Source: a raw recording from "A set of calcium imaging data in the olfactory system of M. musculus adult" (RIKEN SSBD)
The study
In vivo two-photon GCaMP imaging at several levels of the adult mouse olfactory system, comparing activity during nasal airflow (natural breathing, artificial sniffing or continuous flow) and during odors at several dilutions.

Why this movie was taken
It is one of a series of odor recordings. It shows the olfactory bulb of a living, tracheotomized mouse expressing GCaMP3 (brighter when calcium rises) in mitral/tufted cells, probably their dendrites in glomeruli (inferred). Odor: carvone, 1:1000 (dilution from file name). Artificial sniffing, one cycle per 0.6 s (inferred). Both panels show the same 509 x 509 µm field. Left: fluorescence in gray, fixed contrast. Right: dF/F against the mean of 48-53 s; black no change, red +30%, yellow +80%, white +150% or more, blue -25%, cyan -50%. There are 88 frames, 0.429 s apart, 3-frame running mean, covering 39.9-77.3 s of an 81 s recording. Stimulus times are not recorded; onset at about 55 s is inferred from other trials and signal timing; offset unknown. No motion or bleaching correction; single sniffs cannot be resolved, and fast flicker or banding may be aliasing.

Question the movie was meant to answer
Does mitral/tufted cell calcium change around the time of carvone delivery, and if so where, in which direction and for how long?

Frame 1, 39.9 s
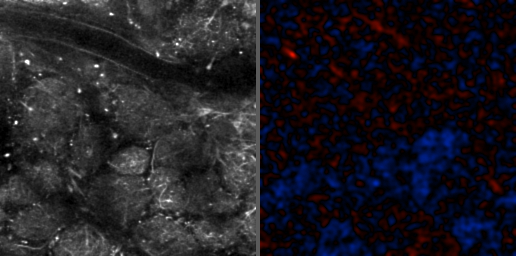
The mouse's olfactory bulb is idling between odors, with mitral/tufted cells close to their pre-odor calcium level. The rounded territories packed below a large blood vessel, which is dark because blood carries no GCaMP3, are probably glomeruli, most of them roughly 60 to 120 µm across. Fine bright processes inside them fit the apical dendritic tufts of mitral/tufted cells, and the darker gaps probably hold unlabelled periglomerular cells and glia.

From other work, each glomerulus collects axons from sensory neurons expressing one odorant receptor. These axons release glutamate onto the tufts, while local interneurons restrain both the axon terminals and the tufts. Airflow alone can drive some glomeruli, because sensory neurons also respond to mechanical pressure. Artificial sniffing therefore keeps the bulb rhythmically active, and carvone will test which glomeruli depart from that baseline, by excitation or by inhibition.

Calcium is already uneven: a few patches, clearest in a glomerulus-sized area right of centre and others near the lower edge, sit modestly below their 48–53 s mean, while most tissue shows only speckled noise. Their glomerular size suggests that the tufts sharing an input fluctuate together, probably with sniff-driven or spontaneous activity, although slow sampling of the sniff cycle could exaggerate this. It precedes the inferred odor onset, so it is not a carvone response.

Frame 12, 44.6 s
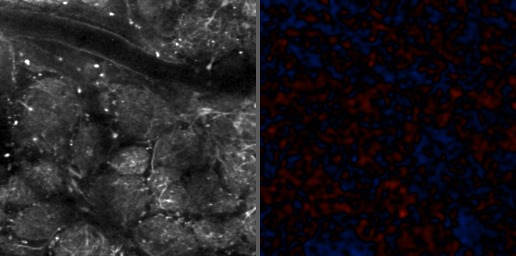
The bulb is still fluctuating around its baseline, and neighbouring glomeruli do not all move together. The depressed patches of the first frame had mostly recovered by 40.8 s. At that moment the compact bright glomerulus near the centre rose slightly while tissue in the larger one just below it stayed a little low, so a shift of the whole field does not easily explain the pattern. Much of the glomerular tissue then sat faintly above its 48–53 s mean until about 43.8 s, before settling back.

The compact glomerulus was raised at 40.8, 42.5 and 43.8 s and weaker in between. Sampling a 0.6 s sniff every 0.429 s would produce a false rhythm of about 1.5 s, so this probably reflects sniff-locked tuft activity. The right-of-centre glomerulus and patches near the lower edge now dip weakly again, which suggests their input rises and falls as a unit. These small swings set the background that a carvone response must exceed.

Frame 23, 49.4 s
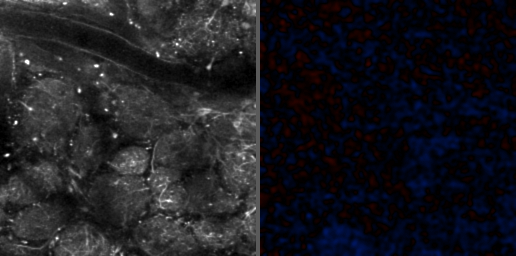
The bulb still shows only small pre-odor fluctuations, but they are now more clearly divided by glomerulus. At 45.5 s two neighbouring small glomeruli near the left edge rose together while most of the field stayed near baseline. Their tufts probably received a brief shared drive from airflow or spontaneous input. By 46.3–46.8 s a fainter rise had spread over much of the glomerular tissue, then faded. The compact central glomerulus rose again at 46.8 and 48.5 s and was weaker at 47.6 s, which roughly fits the aliased sniff rhythm.

A spot about the size of a cell body, in the dark gap between two lower-left glomeruli, brightened from 45.5 s, peaked around 47.6 s and was gone by 49.4 s. It could be a juxtaglomerular cell, perhaps an external tufted cell, firing on its own, although a dim baseline exaggerates dF/F.

Now the right-of-centre glomerulus and tissue at the lower edge dip weakly again. All of this precedes the inferred odor onset.

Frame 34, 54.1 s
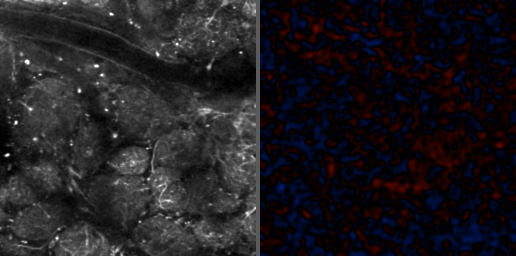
The bulb shows no carvone response yet, and its glomeruli keep drifting separately around baseline. The right-of-centre glomerulus went from low at 49.4 s to high at 51.1 s, as much of the field rose faintly. One at the lower edge followed, low at 49.4–50.2 s and high by 51.5–51.9 s. The compact central glomerulus then dipped by about 5% from 51.9 to 53.7 s, recovering by 54.1 s. Its tufts probably lost some airflow-driven input or received brief local inhibition, but these frames cannot separate the two. A dip this long fits the aliased 1.5 s sniff rhythm I proposed less well, so slower spontaneous fluctuation probably contributes.

The right-of-centre glomerulus is now raised again, no more than at 51.1 s, so its rise needs no odor. A thin raised strip lies just below the compact glomerulus, inside the edge of the larger one. The tissue as a whole is not shifting, so local tuft calcium is likelier there than movement, although a very small local shift cannot be excluded.

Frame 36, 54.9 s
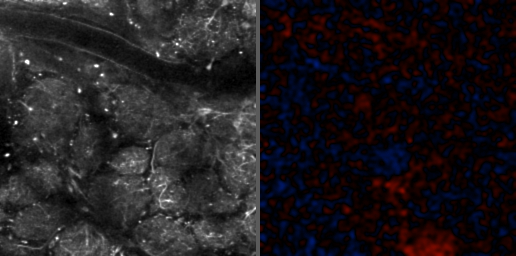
The bulb may be making its first departure from baseline, near the inferred odor onset. Mitral/tufted tufts in a glomerulus at the lower edge, right of the midline, are flat at 54.1–54.5 s and then gain a little calcium at 54.9 s, about 10% in the lowest part of the glomerulus and almost nothing at its upper border. Sensory axons carrying one receptor type are probably beginning to drive them. A rise graded down the field, rather than filling the glomerulus evenly, looks like an onset caught late in the line-by-line scan. The running mean also blends in the next sample, so this glomerulus may simply be sampled later rather than respond earlier than its neighbours. Lower-edge tissue has risen before without odor, so persistence must decide whether this is carvone.

The compact central glomerulus instead falls about 4% below baseline across its whole area, no deeper than in its earlier dip, so lateral inhibition by its neighbours is possible but unproven. The right-of-centre glomerulus fades.

The raised strip just below the compact glomerulus has persisted and become discrete spots inside the larger glomerulus, which supports local tuft calcium there.

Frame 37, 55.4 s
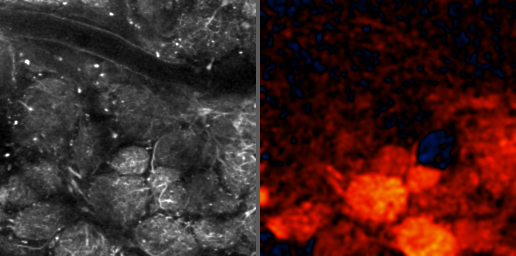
The bulb is now responding, very probably to carvone: within one frame, mitral/tufted tufts gain calcium across several glomeruli, far beyond the earlier drift. The lower-edge glomerulus that moved first reaches about 45%, and the large one below the compact glomerulus matches it from almost nothing, so the first one's head start was slight or only a matter of when it was scanned. The glomerulus with the coiled process rises about 35%, with smaller gains at the lower left. Sharp glomerular borders fit sensory axons of several carvone-sensitive receptor types releasing glutamate onto their own tufts. The fainter rise on the right may be weak activation or out-of-focus neuropil. Tissue beyond the vessel barely changes, so this is not a global brightness shift.

The dim glomerulus just above the coiled-process one, the same right-of-centre glomerulus that drifted before the odor, instead begins to fall, by about 5%, mostly in its left half. Interneurons driven by active neighbours probably inhibit its tufts, though loss of airflow-driven input is possible.

The compact glomerulus has reversed to about +20%, so its dip at 54.9 s was not sustained odor inhibition.

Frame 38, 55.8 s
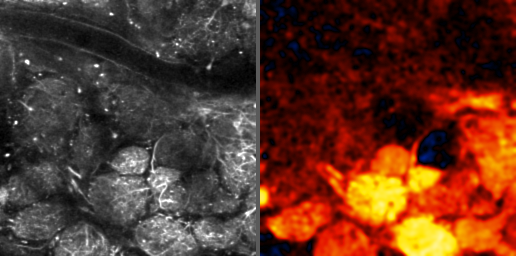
Carvone recruitment is growing in both strength and breadth, as expected if odor-driven sensory input keeps adding calcium to mitral/tufted tufts. The lower-edge glomerulus and the large one below the compact glomerulus lead, at roughly 85–95% and more in places. The coiled-process glomerulus climbs to about 80%, well above the compact one at about 50%. Lower-edge neighbours rise more weakly but at nearly the same time. Receptor types therefore probably differ in carvone sensitivity; differences in latency cannot be read, because the running mean and the line-by-line scan both blur them.

The right-hand tissue reaches about 50%, and a fibrous strip near the vessel slightly more, so real activation there now seems likelier than out-of-focus neuropil alone. The bright process leaving the coiled-process glomerulus also rises. It is probably an apical dendrite carrying spikes or spreading depolarization beyond its tuft.

The left half of the dim glomerulus that this process skirts stays about 5% low, while its right side sits at or just above baseline. Continued inhibition fits; light scattered from active neighbours could mask part of the drop.

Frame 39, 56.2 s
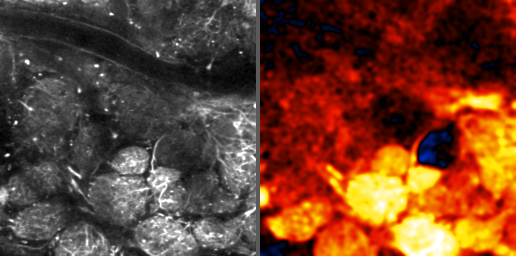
Carvone-driven calcium is still building in the mitral/tufted tufts, probably because repeated odor-laden sniffs add calcium faster than it is cleared and GCaMP3 decays. The lower-edge glomerulus is strongest, nearing 150% in places, with the large one below the compact glomerulus at about 110%. The compact glomerulus reaches about 70%, and the right-hand tissue rises in parallel to a similar level.

Two parallel processes at the left flank of the large glomerulus climb with it, from roughly 45% to 60%. They are probably dendrites of its mitral/tufted cells, carrying the activation beyond the tuft.

The dim glomerulus deepens to about 10% below baseline in its left half only; its right side stays at baseline. Its sharp left border beside strongly excited neighbours favours sustained suppression, though not a particular mechanism, and scattered or out-of-focus light from the active tissue on its right may hide suppression there.

A faint, patchy rise of about 20% now covers the upper-left glomeruli. Weak recruitment is possible, but the rise ignores their borders, so out-of-focus neuropil probably contributes.

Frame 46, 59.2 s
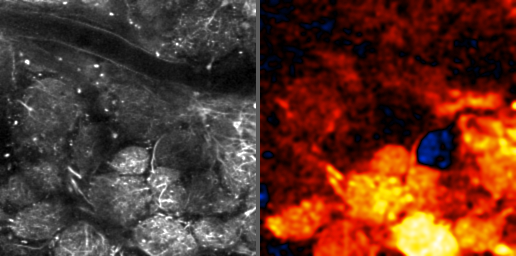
Carvone responses have passed their peak, at about 56.2–56.7 s in most glomeruli, and now diverge by glomerulus. The lower-edge glomerulus holds well above 100%, and the lower-left one loses little. The large one below the compact glomerulus slips from over 100% to about 70%, while the coiled-process glomerulus roughly halves. A bright patch at the left edge, probably a partly visible glomerulus, collapses by 58.0 s and is below baseline by 59.2 s. Such unequal decay is hard to explain by GCaMP3 kinetics alone. Sensory adaptation or feedback inhibition of axon terminals and tufts probably differs between glomeruli; odor offset is unknown and could contribute.

The suppression in the dim glomerulus spreads, from its left half to most of its outline, as its coiled-process neighbour and the tissue on its right weaken. Its inhibition therefore need not track that neighbour and may come from several sources, or from reduced sensory input; part of the apparent spread may be scattered excitation fading from its right side.

I earlier said the upper-left rise ignored borders, but from 56.7 s it filled one rounded glomerulus before fading, so weak tuft recruitment is likelier there.

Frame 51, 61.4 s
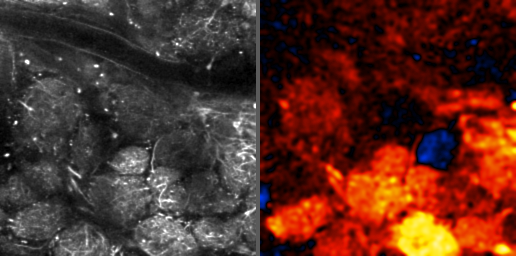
The mitral/tufted cells are still being driven, but their excitation is now sagging slowly across nearly every responding glomerulus. Over 2.2 s the lower-edge glomerulus eases from about 115% to 85–90%, and the large one from about 70% to 50%; the compact and coiled-process glomeruli lose a similar quarter of their smaller signals. In other preparations GCaMP3 clears within about a second once firing stops, so this gentle slope suggests continuing sensory input weakened by adaptation or feedback inhibition, rather than simple indicator decay. Lingering carvone after valve closure would look similar. A small swing of about 1.5 s, shared by most excited glomeruli, rides on the decline, with highs near 58.8 and 60.5 s. That is the period expected when 0.6 s sniffs are sampled every 0.43 s, so the tufts are probably still being driven sniff by sniff.

The parallel processes at the large glomerulus's flank dim too, but so does nearly everything excited, so this does not show which tuft they serve.

Suppression does not fade in step. The dim glomerulus holds its drop while its excited neighbours weaken, and the left-edge patch, strongly active earlier, deepens below baseline by about 60.1 s and stays there. Its tufts thus switched from excitation to lasting suppression, probably through delayed interneuron inhibition or loss of their baseline airflow drive.

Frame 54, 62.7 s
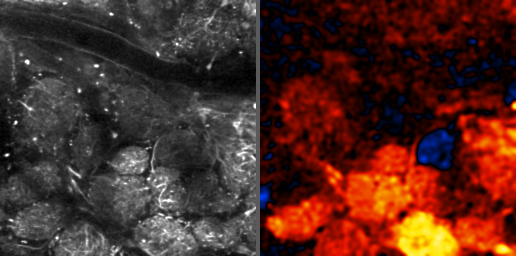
Carvone excitation keeps sagging slowly, but glomeruli and the tissue between them are losing it at different rates. The strongest mitral/tufted tufts change little: the lower-edge glomerulus stays near 80–90%, and the large one slips only slightly, to just under 50%. Weaker responders fade faster. The dim tissue between the coiled-process glomerulus and the right-hand tissue drops from about 20% to 10%, and the fibrous strip near the vessel more than halves, although the right-hand tissue beside it stays active. That strip may therefore carry processes from other glomeruli, though slight movement could contribute.

Most excited glomeruli lift together at 61.8 s and sink again by 62.7 s, another turn of the 1.5 s swing that slow sampling makes of the 0.6 s sniff. Tufts in the lower-edge glomerulus left of the leading one rise with it and end no lower, near 25%, while most neighbours lose ground. Their adaptation may have levelled off, so the odor supply need not be the only thing that is falling.

Suppression persists in the dim glomerulus and the left-edge patch. The dim glomerulus's right side weakened only briefly at 61.8 s, so its inhibition, or loss of input, has not lifted.

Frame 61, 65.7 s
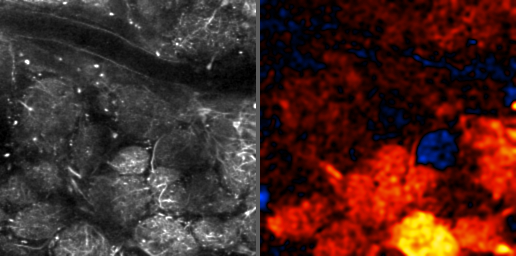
About ten seconds into the response, carvone excitation is narrowing to the most strongly driven mitral/tufted tufts. The leading lower-edge glomerulus holds near 75–85%, while the large one below the compact glomerulus slides from about 50% to 30–35%. Its right part stays somewhat more active than its left even as both decline, so the two parts may receive different drive or belong to separate glomeruli. The lower-left glomerulus also weakens, and the faint upper-left response sinks close to baseline. The compact and coiled-process glomeruli change less, so falling odor supply alone does not easily explain the pattern; glomerulus-specific adaptation or feedback inhibition probably contributes.

The two parallel processes now separate: the upper stays near 40% while the lower fades with the large glomerulus. This weakens my claim that both are its dendrites; the upper may serve another tuft.

The dim glomerulus and left-edge patch remain suppressed, with no rebound.

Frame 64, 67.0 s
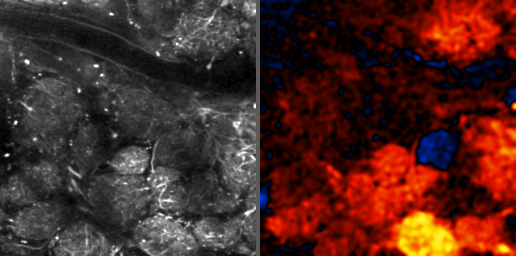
A glomerulus beyond the large vessel, nearly silent until now, is switching on about 11 s into the response, while most carvone-driven glomeruli hold steady or fade. Its mitral/tufted processes rise first along a few diagonal strands at 66.1 s, probably apical dendrite branches. The activity then fills the rounded tuft, going from a little over 10% to about 30%, and more than 40% in its brightest branches, by 67.0 s.

A late, private onset suggests that its tufts crossed a threshold through slow sensory recruitment, release from inhibition or a spontaneous burst; a faint creep upward over the preceding seconds favours gradual recruitment. An odor-off response seems less likely, because the leading glomerulus stays above 70% and the dim glomerulus and left-edge patch remain suppressed, although the offset is unknown.

The lower-edge glomerulus that had held near 25% now fades to about 15%, so its resistance to the general sag was temporary. The upper of the two parallel processes also falls, to about 25%, so its separation from its partner may have been only a delay.

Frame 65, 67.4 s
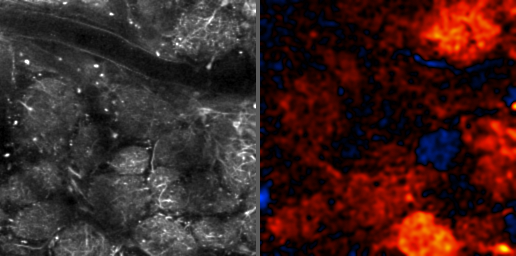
Carvone drive is probably ending: calcium drops in nearly every excited glomerulus below the vessel within one frame, after about 10 s of slow, uneven sagging. The leading lower-edge glomerulus falls from about 75% to 40%, the compact one from about 35% to 10%, and the coiled-process glomerulus, its right-hand lower-edge neighbour and the right-hand tissue also weaken. Such synchrony fits loss of sensory input followed by calcium clearance and GCaMP3 decay better than glomerulus-by-glomerulus adaptation, although a brief pause in drive is possible until the fall persists. The process leaving the coiled-process glomerulus fades too, as its tuft's dendrite should, though in a general fall this is weak evidence.

The glomerulus beyond the vessel stays near 35%, so the fall is probably not global dimming. Its rise began about a second before this drop, and in a repeat carvone trial of the same field it began about five seconds before the same collapse, so an odor-off response does not explain it well.

The dim glomerulus and left-edge patch remain suppressed, so their inhibition, or lost input, outlasts the start of the decline.

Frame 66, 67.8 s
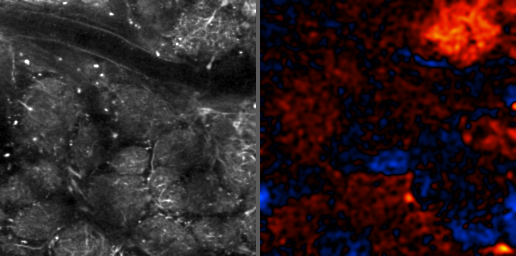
The bulb has lost most of its carvone excitation, and the dim glomerulus is released from suppression at the same time. Mitral/tufted tufts in the leading lower-edge glomerulus fall from about 40% to roughly 5–10%, too complete for a momentary dip, so odor drive has very probably stopped. The running mean stretches what may be a steeper fall. The dim glomerulus, held about 10% low for some 12 s, returns almost to baseline, which ties its suppression to the odor, whether through interneuron inhibition or reduced sensory input.

The compact glomerulus overshoots to about 10% below baseline, and the right-hand lower-edge glomerulus also goes below. Lingering inhibition, or adapted receptors responding less to airflow, could explain this. The left-edge patch stays suppressed, so its recovery differs from the dim glomerulus's.

The glomerulus beyond the vessel neither grows nor falls, staying near 35%. The collapse of odor drive thus has no immediate effect on it, so slow recruitment or a self-sustaining burst fits better than an off response.

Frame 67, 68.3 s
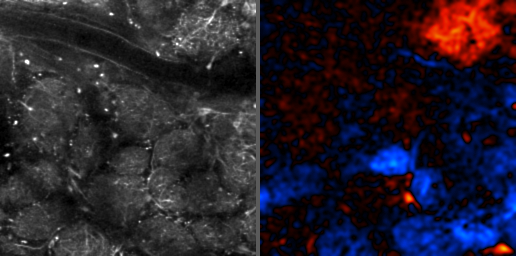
The excited glomeruli are now overshooting: their mitral/tufted calcium falls past the pre-odor level, which GCaMP3 decay alone cannot produce. The compact glomerulus drops to about 25% below baseline and is visibly dimmer in raw fluorescence. The leading lower-edge glomerulus, the coiled-process glomerulus with its outgoing dendrite and the right-hand tissue all cross below baseline, mostly by 10–20%. Their tufts have probably lost part of their airflow-driven activity, through adapted sensory neurons, lingering interneuron inhibition or hyperpolarization after firing.

The dim glomerulus, which carvone suppressed, stays near baseline among these sinking neighbours, so the undershoot seems to follow earlier excitation rather than general dimming. Response size does not set its depth, however: the large glomerulus was driven harder than the compact one but only nears baseline. The compact glomerulus's brighter rest suggests more ongoing activity to lose, though brighter rest can also mean more indicator.

The glomerulus beyond the vessel only begins to ease, to about 30%, and so clearly outlasts the odor-driven excitation elsewhere. A cell-sized spot at the border of the large and coiled-process glomeruli also stays high, near 45%, perhaps a juxtaglomerular cell.

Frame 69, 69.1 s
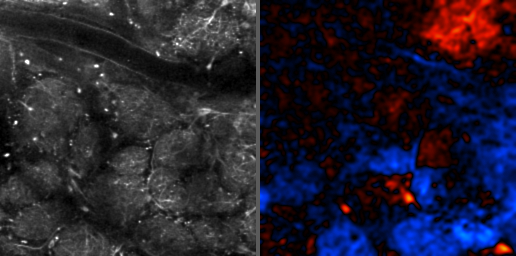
The dim glomerulus that carvone suppressed is now rebounding. Its mitral/tufted tufts go from near baseline at 68.3 s through a faint rise at 68.7 s to about 5–10% above baseline at 69.1 s, filling its outline up to a sharp border. This mirrors its formerly excited neighbours, which remain below baseline. Release from interneuron inhibition, with rebound firing or renewed airflow drive, would probably do this, though a rise this small resembles the pre-odor drift and must persist to count.

The undershoot is no longer uniform. The compact glomerulus recovers to about 15–20% below baseline, while the right-hand tissue sinks further and the leading lower-edge glomerulus stays low. Each glomerulus therefore probably regains its ongoing activity on its own schedule.

The glomerulus beyond the vessel eases to about 20–25%, so its late activation is declining. The cell-sized spot that flashed before the odor, in the gap between two lower-left glomeruli, rises again to over 30%. The tissue is not shifting, so it is probably the same juxtaglomerular cell firing, this time after odor drive ended.

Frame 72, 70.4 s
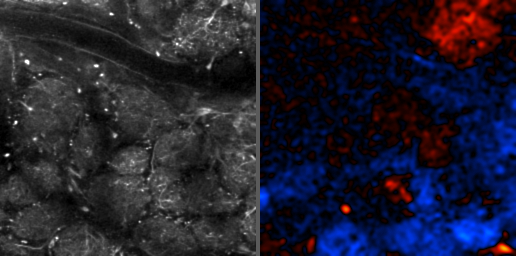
The dim glomerulus's rebound is persisting. Its mitral/tufted tufts peak at about 10% above baseline around 69.6 s and ease only slightly by 70.4 s, still filling the same sharp outline. That makes release from odor-linked suppression likelier than a chance fluctuation, though the rise is small. The glomerulus between the compact one and the vessel also lifts faintly and fills its rounded outline by 70.0 s, so renewed airflow drive may be reaching more than one tuft.

The undershoot is clearing unevenly. The compact glomerulus recovers to roughly 10% below baseline, while the lower-edge glomeruli and right-hand tissue stay low, the right-hand lower-edge one by about 20–25%. Adaptation or inhibition therefore probably lasts longer there.

Single cells follow their own course. The spot between the lower-left glomeruli peaks near 40% at 70.0 s, as it also does after odor drive ends in two repeat trials, so this cell probably responds to the offset. At the right margin of the large glomerulus a bright spot falls from about 65% to 30% or less. The glomerulus beyond the vessel drifts to about 15%, a slow decline that suggests waning continued activity rather than GCaMP3 decay alone.

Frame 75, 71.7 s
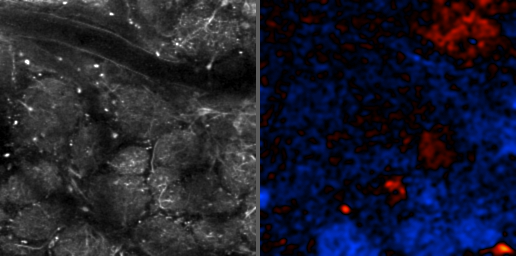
The bulb is settling, but the rebound in the dim glomerulus is still clear. Its mitral/tufted tufts fill their whole outline most evenly at 70.9 s, then ease slightly, to just under 10%, by 71.7 s. Lasting more than 2 s within one sharp border, the rebound probably reflects released inhibition or renewed airflow drive. The faint lift between the compact glomerulus and the vessel instead breaks into speckle by 71.3 s, so it does not support my suggestion that airflow drive was returning there.

The right-hand lower-edge glomerulus recovers to roughly 15–20% below baseline and the compact one comes close to baseline. Other lower-edge tufts and the left-edge patch stay low, so adaptation or inhibition clears unevenly. A faint deficit across much of the field could include bleaching.

Beyond the vessel, the late activation wanes to about 10%, with patches near 20%, along its branches. The cell-sized spot between the lower-left glomeruli begins to decline, from about 40% to just over 30%, as expected of a calcium transient in one cell.

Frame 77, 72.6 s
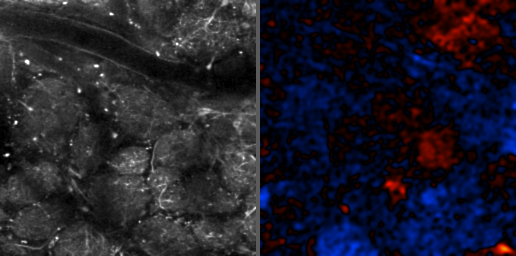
The bulb is still climbing out of its post-carvone undershoot, and the dim glomerulus's rebound strengthens again instead of dying away. Its mitral/tufted tufts go from just under 10%, mostly on the left side, to over 10% across the whole outline by 72.1–72.6 s. This second rise fits renewed or enhanced airflow drive better than one rebound burst. Highs near 69.6, 70.9 and 72.6 s loosely match the aliased sniff rhythm, but the swings are small.

The leading and right-hand lower-edge glomeruli recover to roughly 10% below baseline, and part of the right-hand tissue reaches baseline. The lower-edge glomerulus to their left and the left-edge patch stay low, so recovery remains glomerulus-specific and bleaching alone cannot explain their deficit.

The glomerulus beyond the vessel holds near 10%, so its late activity lingers only weakly. The cell-sized spot between the lower-left glomeruli falls by half, from about 30% to 15%, with no matching shift of the tissue, so its transient of about four seconds was very probably calcium in a single cell.

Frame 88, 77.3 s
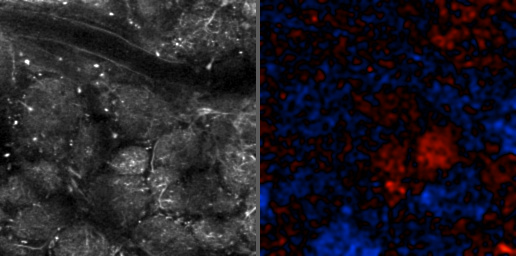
About ten seconds after carvone drive apparently ended, most of the bulb is close to its pre-odor state, but the dim glomerulus's rebound still has not faded. Its mitral/tufted tufts stay near 10% until 75.6 s, weaken to about 5% at 76.4 s, then reach about 15%. The compact glomerulus swings with it, from slightly below baseline to about 10% above, and the right-hand tissue also lifts. This shared swing probably reflects restored airflow drive, although one frame of recovery resembles the pre-odor fluctuations and aliasing could shape it.

Calcium near or above baseline in formerly undershooting glomeruli means bleaching is minor there. The lower-edge glomerulus left of the leading one stays roughly 10–15% low, as does the lower part of the coiled-process glomerulus, so adaptation or inhibition probably lingers locally.

The glomerulus beyond the vessel fades to about 5%, 10% in patches, while a bright spot at the upper right of the large one remains. Carvone therefore leaves excitation, suppression and aftereffects with different lifetimes in different glomeruli.

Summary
Each glomerulus gathers sensory axons expressing one odorant receptor, and these axons excite mitral/tufted tufts under control by local interneurons. From 39.9 to 54.5 s, tuft calcium drifted mildly and separately between glomeruli, probably with airflow and spontaneous activity. From 54.9–55.4 s several glomeruli below the vessel gained calcium almost together, peaking near 56.2–56.7 s at above 100% in the strongest, while the dim glomerulus right of centre fell about 10%, at first only in its left half. Excitation then sagged unevenly for about 10 s, probably through adaptation or feedback inhibition, with a small shared 1.5 s swing that fits aliased sniffs. The left-edge patch switched from excitation to suppression by 59.2 s. At 67.4–67.8 s most excitation collapsed together and the dim glomerulus recovered, so odor drive had probably ended. Many formerly excited tufts then undershot, the compact one by about 25%, while the dim glomerulus rebounded to 10–15%. Most approached baseline by 77.3 s. A glomerulus beyond the vessel activated from about 66.1 s, reached about 35% and faded slowly, and a single juxtaglomerular-sized cell fired after the collapse.

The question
Yes: mitral/tufted calcium changes strongly around the inferred carvone delivery. Excitation fills many glomeruli below the vessel from 54.9–55.4 s to about 67.4 s (compare 55.4 and 62.7 s). The dim glomerulus is suppressed from 55.4 to about 67.4 s, and the left-edge patch from about 59 s onward. After the collapse, undershoot (68.3 s) and rebound (69.1–77.3 s) last several seconds, in places to the end.

The movie answers where, in which direction and for how long clearly. Two further carvone trials of the same field show the same glomeruli excited and suppressed, with onset and collapse at nearly the same times, so this is a stimulus-locked response rather than drift. Attribution to carvone itself stays partial, because stimulus times are not recorded and there is no air-only control. Which glomerulus responds first cannot be read: the line-by-line scan and running mean create apparent leads that change between trials. Fractional changes are also underestimated, most in dim tissue, because the detector offset was not subtracted.

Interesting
1. The dim glomerulus, the same right-of-centre one that fluctuated before odor, was suppressed and then rebounded, and did so in the repeat trials. Carvone may recruit inhibition onto its tufts or reduce airflow-driven input. In other mouse recordings odor suppression was rare in both sensory input (2 of 103 glomeruli) and mitral/tufted output (9 of 500), and sensory input stayed more stable than output when odor was repeated [PMC8474650]. I am confident of the sequence, not the cause. Imaging sensory axon terminals there, with and without local GABA receptor block, would help separate these.

2. Undershoot did not scale with excitation: the compact glomerulus, bright at rest, sank deepest, closely followed by a right-hand lower-edge one, while the more strongly driven large one barely undershot. Across glomeruli, and in all three trials, brighter rest went with deeper undershoot. Its depth may depend on how much ongoing activity a tuft can lose, although indicator level and the detector offset could mimic part of this. Confidence is moderate. Stopping nasal airflow would measure that activity.

3. The glomerulus beyond the vessel switched on about 1.3 s before the general collapse and outlasted it. In one repeat it switched on about five seconds before the collapse, and in the other it rose only weakly near it. Late activation therefore recurs with carvone but at a variable time, which fits slow recruitment or disinhibition better than an off response; a spontaneous burst is less likely but possible. By contrast, the cell between the lower-left glomeruli fired about 2–3 s after the collapse in every trial, a reproducible offset response, although it also fired before the odor. Logged valve times, varied odor durations and air-only trials would test both.

